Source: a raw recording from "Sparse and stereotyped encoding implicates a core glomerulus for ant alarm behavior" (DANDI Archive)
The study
The authors image odour-evoked calcium responses in the antennal lobe of living clonal raider ants (Ooceraea biroi), using alarm pheromones, general odorants and a paraffin oil control, to ask how alarm pheromones are represented across glomeruli and how alike this is between individuals.

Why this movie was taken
It is one of many odour trials across ants, not chosen for what it shows. A worker (97-104 days into adulthood; ObirOrco-QF2, 15xQUAS-GCaMP6s, ie1-DsRed) receives the alarm pheromone 4-methyl-3-hexanol (3%) from 2.3 to 7.3 s. GCaMP6s in olfactory sensory neuron axons brightens as calcium rises. Right antennal lobe; up lateral, right anterior, though the picture may be rotated or mirrored. Two-photon, 0.83 volumes/s, 40 frames, 0-47.18 s; 0.385 µm per pixel. Maximum projection of 8 of 33 planes (35-140 µm deep, 15 µm apart), so depths overlap. Left: fluorescence, dim planes brightened. Right: largest dF/F among planes against the first two volumes, black 0% or less, white +289%; falls are not shown. Sideways movement was corrected per plane; depth drift or tissue movement can cause speckle, patches or bright edges. Bleaching is uncorrected.

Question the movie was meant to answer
Does calcium in the antennal lobe change around the odour, and if so where, when and for how long?

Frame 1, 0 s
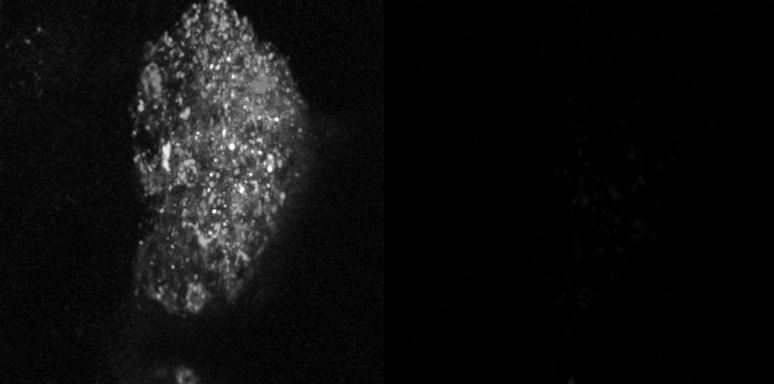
The olfactory sensory neurons of this ant have cell bodies in the antenna and send axons into the antennal lobe, where they end in glomeruli. In insects generally, neurons expressing the same odorant receptor converge on the same glomerulus, and clonal raider ants have about 500 of them. Each receptor pairs with Orco to form an odour-gated cation channel. Odour binding depolarises the neuron, spikes travel to the lobe, and calcium enters the axon terminals through voltage-gated channels, driving transmitter release onto projection neurons and local interneurons. GCaMP6s, expressed through Orco, reports that presynaptic calcium, so the signal is sensory input to the lobe rather than its output. The experiment asks which glomeruli 4-methyl-3-hexanol recruits, and whether they are few or many.

No odour has arrived yet, so the lobe is at rest. The terminals already glow as dense puncta and a few larger, glomerulus-like patches, reflecting resting calcium, uneven GCaMP6s expression and overlapping depths, and possibly some autofluorescence; brightness here therefore does not mean activity. The dF/F map is nearly black, which is partly built in because this volume belongs to its own baseline. Its faint specks probably reflect noise, slight movement or spontaneous fluctuation.

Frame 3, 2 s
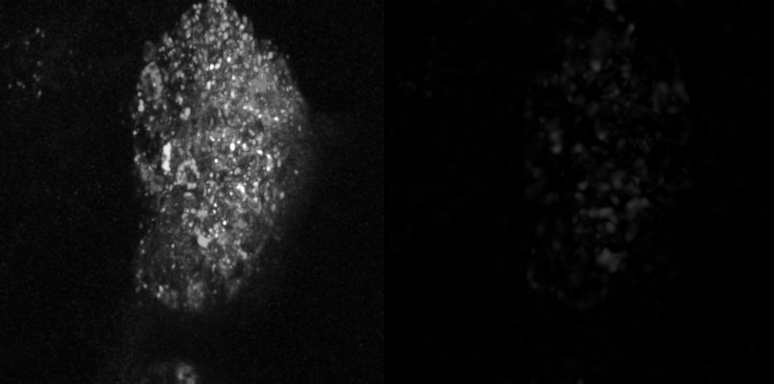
The lobe has probably shifted in depth just as the odour begins, and no clear odour-evoked calcium response can be separated from that shift yet. This third volume starts at about 2.4 s, just after the 2.3 s onset, so receptor neurons may be starting to fire. However, the terminals change texture throughout the lobe: a ring-shaped glomerulus at its lower end blurs, another near one edge changes outline, and puncta appear or vanish. Calcium entry should brighten existing terminals in place without redrawing their shapes.

The dF/F map now shows weak, scattered patches across most of the lobe, far below its maximum. Most probably come from terminals moving into the imaged planes, perhaps because muscles or the gut moved the brain; whether the odour triggered this is unknown. A small early calcium rise could be hidden among them, for instance in the broader patch toward the lower end. A true response should persist or strengthen in the same glomeruli.

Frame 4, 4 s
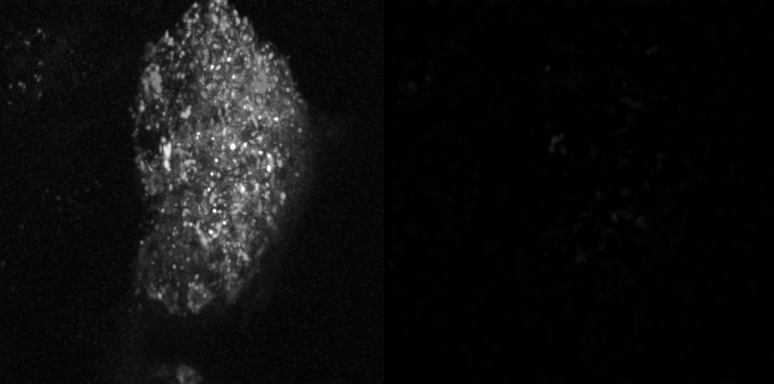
The lobe has apparently slipped back toward its resting depth, and most receptor neuron terminals show no detectable calcium rise after more than a second of odour delivery. The scattered dF/F patches of the last volume have largely gone, including the broader one toward the lower end, and the ring-shaped glomerulus there is distinct again. This reversal supports transient brain movement as their source and argues against a sustained calcium response in those places.

One small, weak patch now stands out in the map, next to the brightest elongated patch of terminals near one edge of the lobe. It could be an early, sparse response, since an odour recruiting few receptor types should light only a few glomeruli. However, a branched shape has appeared there while nearby outlines also changed, so residual movement explains it equally well. Odour may also still be travelling to the antenna, so it is too early to call this ant unresponsive.

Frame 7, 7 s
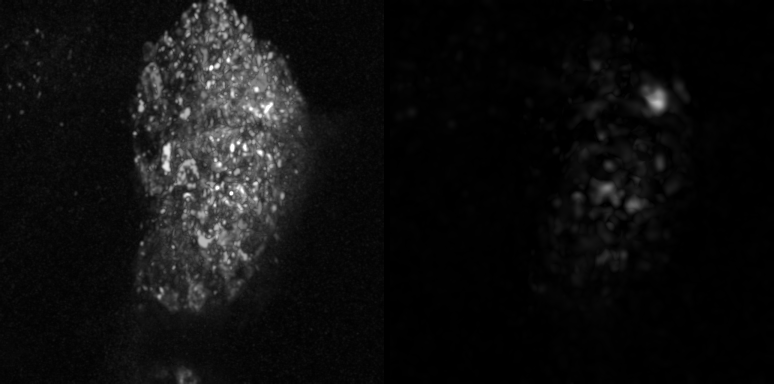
Odour-evoked calcium is now entering receptor neuron terminals, most strongly in one glomerulus-sized focus near the lobe edge opposite the brightest elongated patch. It was faint at 6 s and reaches about +200% by 7 s, and the terminals there brighten in the fluorescence too. Growth in one place across two volumes is what the earlier shifts lacked. A weaker cluster in the middle of the lobe rises in the same step. The candidate patch at 4 s had vanished by 5 s, so it was probably movement or noise.

Transduction and GCaMP6s take well under several seconds, so the lag after nominal onset probably reflects odour delivery. In the same laboratory's recordings, responses were typically not detected in the first five volumes (PMC11265976), which cover about 5 s here, so this ant is not unusually slow. The mid-lobe focus gains calcium about in proportion to the strongest one, so nothing yet shows receptors joining in at different times. Some outlines also change at 7 s, so the dim, widespread patches may be partly movement; whether they persist will separate these.

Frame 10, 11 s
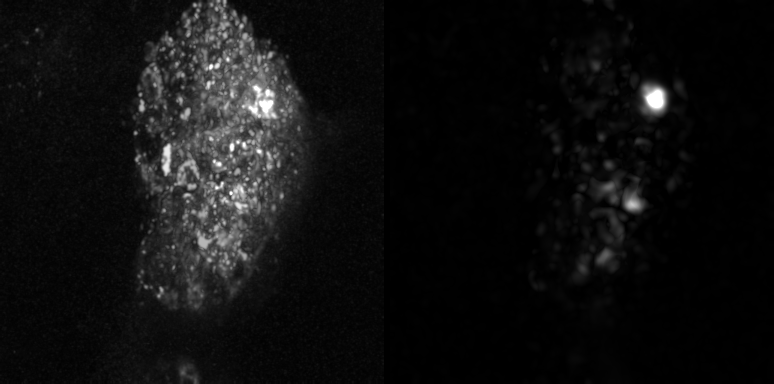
The receptor neurons feeding the glomerulus near the lobe edge keep their terminals loaded with calcium well after the odour should have ended at 7.3 s. Its dF/F climbs steeply to 8 s and reaches the map's ceiling of +289%; the part at the ceiling nearly triples by 10 s and is slightly smaller at 11 s, so calcium kept building after nominal offset and the true peak is hidden. The terminals brighten in place as a compact cluster, which depth drift would hardly produce so steadily. Lingering or late-arriving odour, continued receptor firing and slow GCaMP6s decay could each prolong the signal.

A second, weaker focus in mid-lobe strengthens to about +210% at 10 s and holds, and a third, below it, emerges by 8 s and persists; both are probably responding glomeruli. The patch beside the mid-lobe focus fades at 8 s and returns at 10 s, so movement probably contributes there, as it may to the thin arcs below. Most other terminals show only faint, shifting specks, suggesting that this odour strongly drives few receptor types in the sampled planes.

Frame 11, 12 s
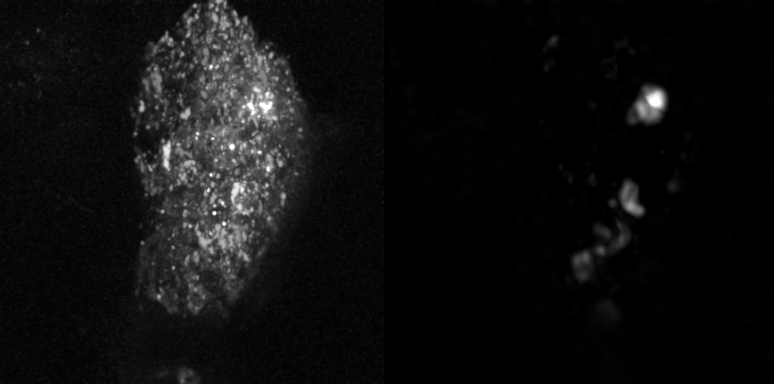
The receptor neuron terminals in the strongest glomerulus still hold high calcium about 5 s after nominal odour offset. Its core remains at the map's ceiling, though over a smaller area. A weaker lobed region now extends from it toward mid-lobe, which could be a neighbouring glomerulus or another depth of the same one.

The brain has probably moved again, because puncta and outlines change throughout the lobe within one volume, too abruptly for calcium decay. The faint specks almost disappear, as expected if the tissue now lies nearer its baseline depth, although dimming below baseline would also look black. The patch beside the mid-lobe focus vanishes with them, strengthening the case that it was largely movement.

The mid-lobe focus survives as an elongated body matching newly bright terminals, and weaker signals below it persist in altered shapes. These probably remain genuine responses, but their new outlines should not be read as calcium spreading between glomeruli.

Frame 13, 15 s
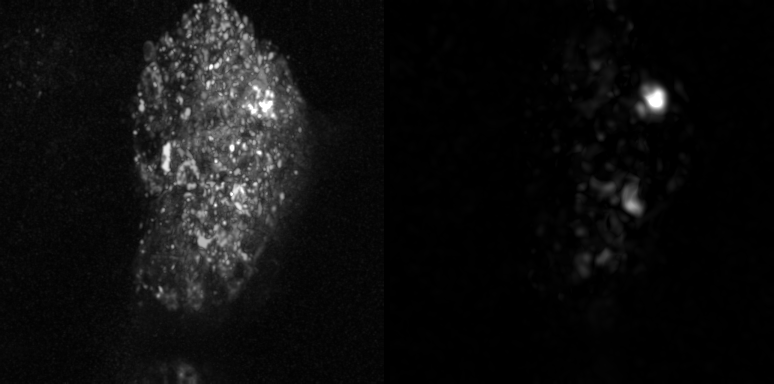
The receptor neurons of the strongest glomerulus still hold calcium high in their terminals almost 8 s after nominal odour offset. Its core stays at the map's ceiling through 15 s and keeps its position while the tissue around it changes. The part at the ceiling is only about half its 10 s extent, however, and the terminals are roughly a tenth dimmer in the fluorescence, so a slow decline may already have begun; movement could supply part of this. GCaMP6s usually decays within a few seconds, so the neurons are probably still firing, perhaps to lingering odour.

The mid-lobe glomerulus also remains active, mainly in its lower part, while the weaker signals below it dim and break up, consistent with calcium clearing from weakly driven terminals.

The brain is apparently drifting back from its 12 s position: many small outlines resharpen, and faint specks return across the lobe. The patch beside the mid-lobe focus reappears with them, again pointing to movement. The lobed extension of the strongest glomerulus shrinks to a small neighbouring spot over the same volumes, so depth change and decay cannot be separated there.

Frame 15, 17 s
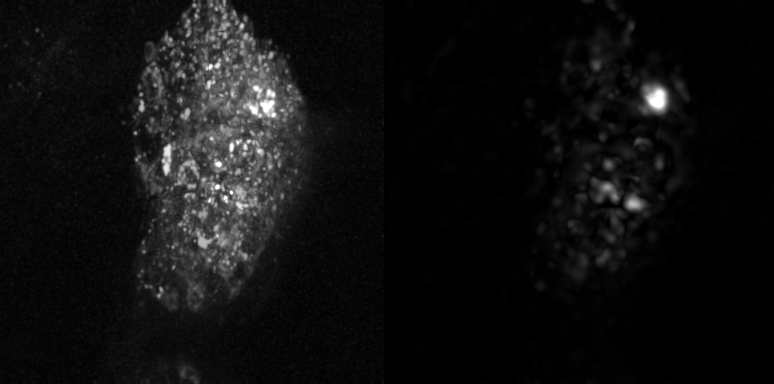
The receptor neurons of the strongest glomerulus still hold terminal calcium high almost 10 s after nominal odour offset. Its core remains at the map's ceiling and in place from 15 to 17 s, with no visible decline, although a fall above the ceiling would be hidden. The small spot beside it fades by 17 s, through either calcium clearance or a change of depth.

The brain probably shifts again between 16 and 17 s, because terminals in mid-lobe are redrawn while faint patches and arcs appear across much of the lobe. Fresh calcium entry into so many glomeruli this late is less likely. The mid-lobe focus loses its upper arm but keeps a compact lower core, so that glomerulus is probably still active.

The patch beside it strengthens from 16 s, again as the specks increase. Movement explains this, but its repeated return to one site leaves open a responding glomerulus slipping in and out of the widely spaced planes.

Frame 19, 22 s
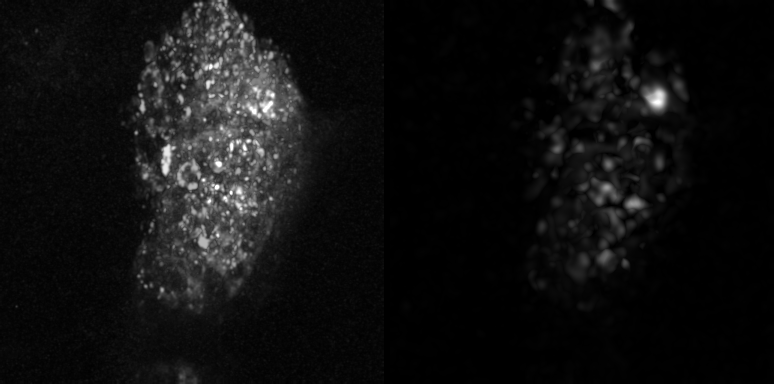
The receptor neurons of the strongest glomerulus are now steadily clearing calcium from their terminals. Its saturated core contracts from 17 to 22 s, leaving only a small part near +289% almost 15 s after nominal odour offset, and its terminals dim in the fluorescence too. The core had already been smaller at 12 to 15 s than at 10 s, but with the brain moving; this is the first fall that continues over several volumes. The faint specks elsewhere rise and fall over the same volumes, so a change of depth alone explains this steady loss poorly. Firing is probably waning as odour leaves the antenna, with calcium extrusion and slow GCaMP6s unbinding setting the tail.

The compact core of the mid-lobe glomerulus dims in parallel, by about a fifth, supporting a shared decline in sensory drive. The patch beside it barely fades and no longer follows the specks. It could be a slower response, but terminals displaced since 16 s would look equally steady, so its identity remains unresolved.

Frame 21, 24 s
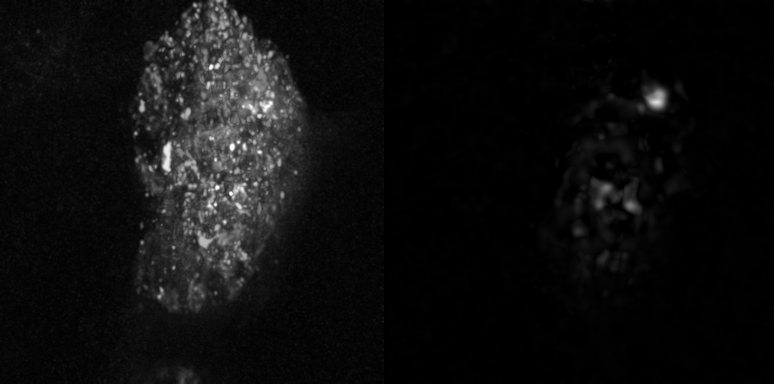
The receptor neurons of the strongest glomerulus still hold raised calcium almost 17 s after nominal odour offset, and their clearance is slow. The core barely changes from 22 to 23 s, then dims in place at 24 s, with little or none of it left at the map's ceiling. That last step coincides with another brain shift, so it cannot be read as decay alone.

The shift is abrupt: within one volume the ring-shaped glomerulus beside the brightest elongated patch blurs, many puncta are redrawn and most faint specks vanish. Calcium could not plausibly clear so widely at once. The mid-lobe glomerulus regains its upper arm, much as at 12 s, probably because a similar depth is back in view rather than because calcium has re-entered.

The patch beside it now survives the loss of specks, unlike at 12 s. This weakens my movement explanation and favours a later or slower response there, although a displaced bright structure remains possible.

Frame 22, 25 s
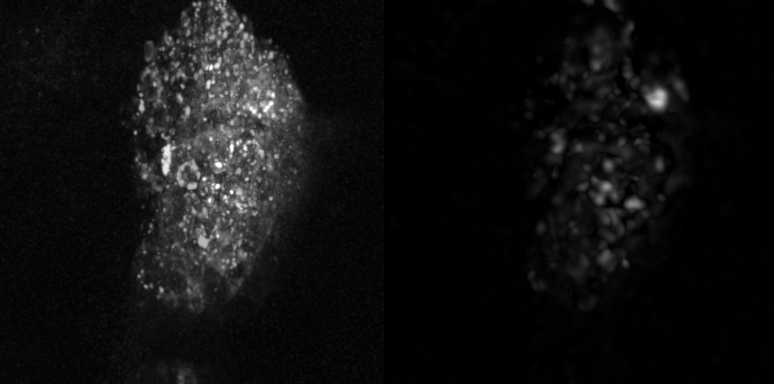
The receptor neurons of the strongest glomerulus are still clearing calcium slowly, with dF/F well above baseline almost 18 s after nominal odour offset. Its core keeps its place and roughly its 24 s brightness. The ring-shaped glomerulus sharpens again, so the brain has probably slipped back toward its earlier depth, yet the core does not return to the map's ceiling. This suggests that the dimming at 24 s was at least partly real clearance, although the depth need not match exactly.

Faint patches reappear across the whole lobe within one volume, including one at the brightest elongated patch of terminals. Movement probably explains them, since so many glomeruli are unlikely to be recruited together this late.

The mid-lobe glomerulus loses its upper arm again but keeps its compact core, confirming that the arm depends on depth. The patch beside it has now survived shifts both ways, which modestly favours a real, slow response.

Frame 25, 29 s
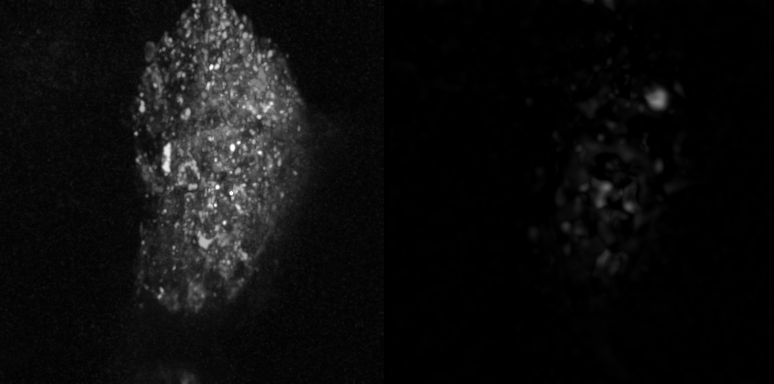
The receptor neurons of the strongest glomerulus continue to clear calcium slowly, and their terminals are still clearly above baseline almost 22 s after nominal odour offset. From 25 to 28 s the brain holds nearly still, since the ring-shaped glomerulus and most puncta keep their outlines. Over those volumes the core dims gradually in place, and the compact mid-lobe core fades slightly too, while the faint patch at the brightest elongated terminals barely changes. This is the clearest evidence yet that the decline is real clearance, and that the widespread patches are a fixed displacement from the baseline position.

At 29 s the brain shifts abruptly: the ring loses definition, most faint patches vanish together, and the mid-lobe glomerulus regains its upper arm, as at 12 and 24 s. The strongest core dims further, but movement may contribute to that step. The patch beside the mid-lobe focus survives again, though narrower and weaker, which still modestly favours a slow response there.

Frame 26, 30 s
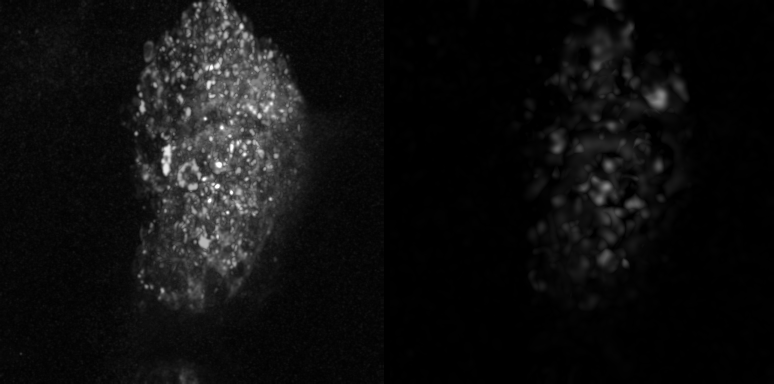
The receptor neurons of the strongest glomerulus still hold raised calcium almost 23 s after nominal odour offset. Their terminals keep their place and roughly their 29 s brightness, while the ring-shaped glomerulus sharpens again and the brain probably slips back toward its earlier depth. The core does not rebound with that return, so much of the dimming since 25 s was probably real clearance rather than loss from view.

Faint patches return from one end of the lobe to the other within a single volume, including at the brightest elongated terminals. This again fits displaced resting fluorescence far better than a second, lobe-wide odour response.

The mid-lobe glomerulus shrinks back to its compact core, which is dimmer than in the similar view from 25 to 28 s, so its calcium is probably clearing too. The patch beside it now outshines it and broadens with the specks, while a separate spot above that patch returns, as it was from 25 to 28 s. Movement therefore shapes the patch's signal, which weakens the case for a slow response there.

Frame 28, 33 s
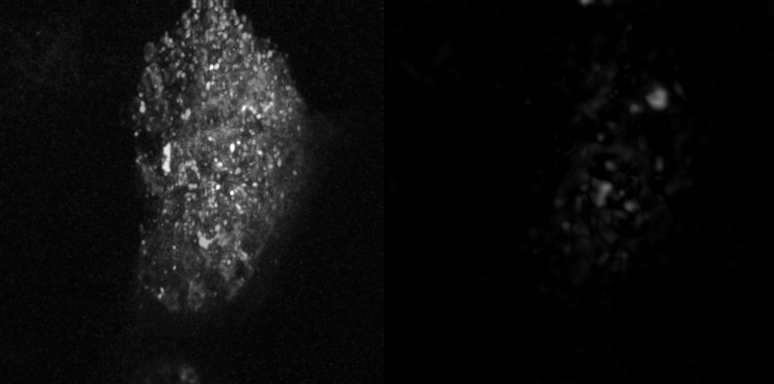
The receptor neurons of the strongest glomerulus still hold raised calcium about 25 s after nominal odour offset. Their terminals brighten slightly at 31 s, along with the faint patches, then dim at 33 s to about a tenth below their 29 s level, when the specks were similarly sparse. Slow clearance fits that comparison, although movement is a large part of each step.

The brain shifts abruptly between 31 and 33 s, after a nearly still interval: the ring-shaped glomerulus breaks up, many puncta are redrawn, and most faint patches vanish, including the one at the brightest elongated terminals. That patch had strengthened slightly at 31 s, but its sudden loss again points to displaced resting fluorescence. The strongest core survives in place, as expected of a real calcium rise in a glomerulus deep enough to stay in view.

The mid-lobe glomerulus shrinks to a small spot, weaker than in the matching view at 29 s, so calcium is probably still leaving its terminals. The patch beside it joins into one elongated body and is now the brighter of the two. A response remains possible there, but movement clearly sets much of its shape.

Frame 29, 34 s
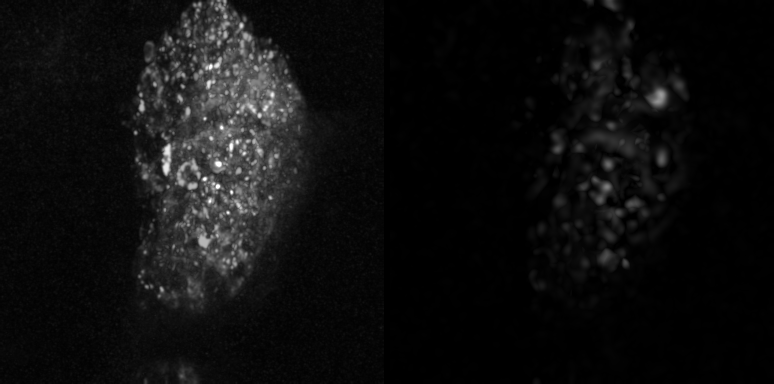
The receptor neurons of the strongest glomerulus still hold raised calcium almost 27 s after nominal odour offset. Their core stays in place and brightens from about +130% to +160%, returning to its 31 s level. Because the specks return in the same volume, this is probably a change of depth rather than fresh calcium entry.

The brain has probably slipped back again: the ring-shaped glomerulus sharpens within one volume, and faint patches return across the lobe, including at the brightest elongated terminals and as a broad mid-lobe arc. The same pairing at 25 and 30 s makes displaced resting fluorescence much likelier than renewed input to many receptor types. These brief excursions have come closer together since 24 s, perhaps through intermittent muscle or gut contractions, although their source is not visible.

The mid-lobe glomerulus widens to its compact core but stays slightly dimmer than in the similar views at 30 and 31 s, consistent with continuing clearance. The patch beside it breaks from one elongated body into separate spots and brightens with the specks, so a slow response there remains unproven.

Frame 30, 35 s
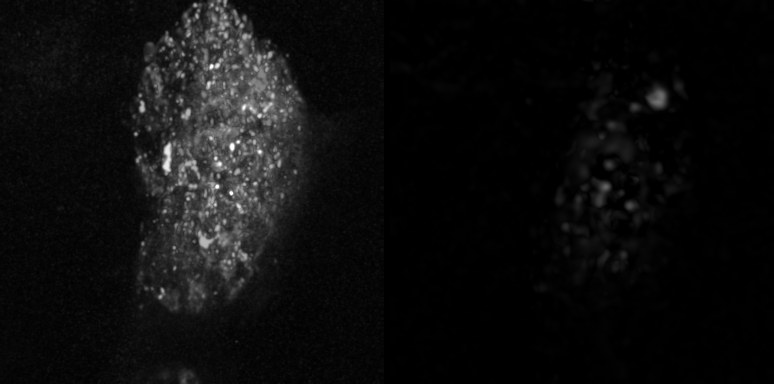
The receptor neurons of the strongest glomerulus still hold raised calcium about 28 s after nominal odour offset. Their core keeps its place but becomes dimmer and more even within one volume. Calcium clearance may contribute, since it is also slightly below its level in the similar view at 33 s, but this step coincides with another brain shift, so its size cannot be taken as a decay rate.

The ring-shaped glomerulus loses definition, many puncta are redrawn, and most faint patches vanish together, including the one at the brightest elongated terminals. This reverses the 34 s change, as at 29 and 33 s, and again fits displaced resting fluorescence. The broad mid-lobe arc fades to a diffuse haze, so it was probably largely movement too.

The mid-lobe glomerulus shrinks to a compact spot at nearly its 33 s brightness, so its terminals may retain a little raised calcium. The patch beside it rejoins into one elongated body, brighter than that spot. Its shape has now alternated with depth several times, so it is poor evidence for a response.

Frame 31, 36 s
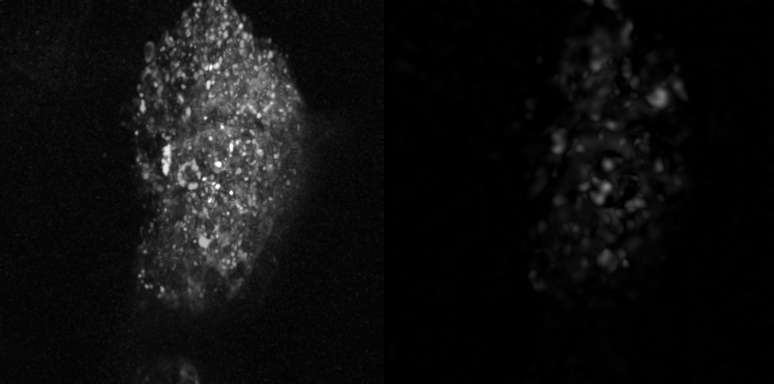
The receptor neurons of the strongest glomerulus still hold raised calcium about 29 s after nominal odour offset. Their terminals keep their place, notched outline and brightness while dF/F rises across most of the lobe. In the similar view at 34 s they were about a quarter brighter, so slow clearance is probably continuing, though the two depths need not match exactly.

The brain has probably slipped back toward its earlier depth: the ring-shaped glomerulus sharpens within one volume, and faint patches return along the whole lobe, including at the brightest elongated terminals. A rounded structure beyond the lobe's lower end also gains a clearer outline, so the displacement apparently involves more than the lobe. This again argues against renewed sensory input to many glomeruli.

The mid-lobe glomerulus widens with the specks but hardly brightens, and it is now only modestly stronger than patches attributed to movement. The patch beside it keeps its position and brightens, with its parts more distinct, so a slow response there remains unproven.

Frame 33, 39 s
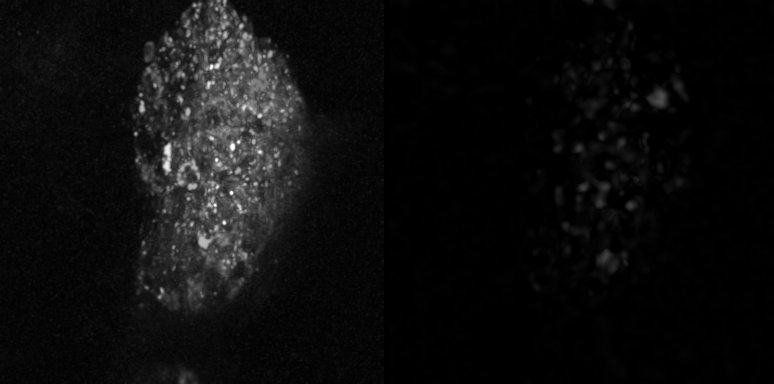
The receptor neurons of the strongest glomerulus still hold raised calcium almost 32 s after nominal odour offset. Their core changes little from 36 to 38 s, then dims in place at 39 s, keeping its notched outline. Slow clearance probably contributes, but the step coincides with another brain shift, so the amount cannot be read from it.

From 36 to 38 s the brain nearly holds still and the faint patches only strengthen slightly. Within the next volume they fade across the lobe, including at the brightest elongated terminals, while puncta and the structure beyond the lower end are redrawn. This again fits displaced resting fluorescence. Unlike at 29, 33 and 35 s, the ring-shaped glomerulus stays distinct, so the brain does not simply alternate between two positions.

The mid-lobe glomerulus shrinks to a compact spot, its weakest since the response began, so little raised calcium probably remains there. The patch beside it keeps a two-part outline but drops by about half along with the specks, which ties most of its signal to movement.

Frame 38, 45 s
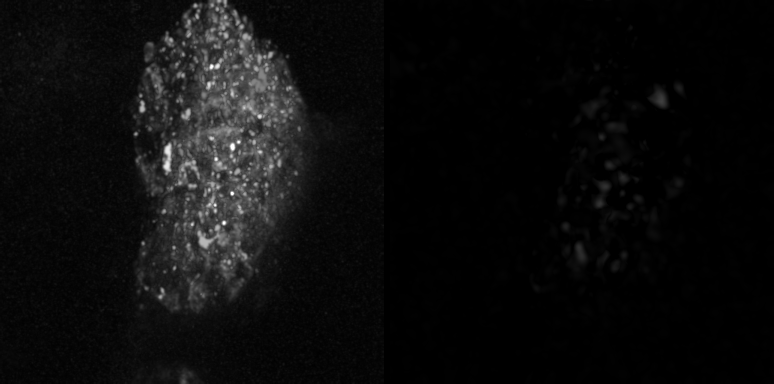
The receptor neurons of the strongest glomerulus still hold some raised calcium almost 38 s after nominal odour offset. Their core brightens by degrees from 39 to 42 s, then dims in place to about +65% by 45 s. The rebound means part of the 39 s dimming was movement. Since 24 s the signal has halved roughly every 11 s, so clearance is very slow, though brain shifts blur the exact rate. Lingering weak firing is possible, and a lasting depth offset could add to the signal.

The brain keeps moving, in smaller steps than before: the ring-shaped glomerulus sharpens and blurs, and faint patches fade at 41 s, spread across the lobe at 42 s and largely vanish by 45 s. A patch near the lower end disappears, returns at 44 s, then is replaced by one beside it, which fits displaced resting fluorescence.

The mid-lobe glomerulus is a weak spot at 40 s and from 41 s breaks into specks like those around it, so its terminals have probably cleared most of their calcium. The patch beside it joins and brightens from 40 to 42 s, then splits into two dim parts. It rises and falls with the specks, so I would not call this renewed sensory input.

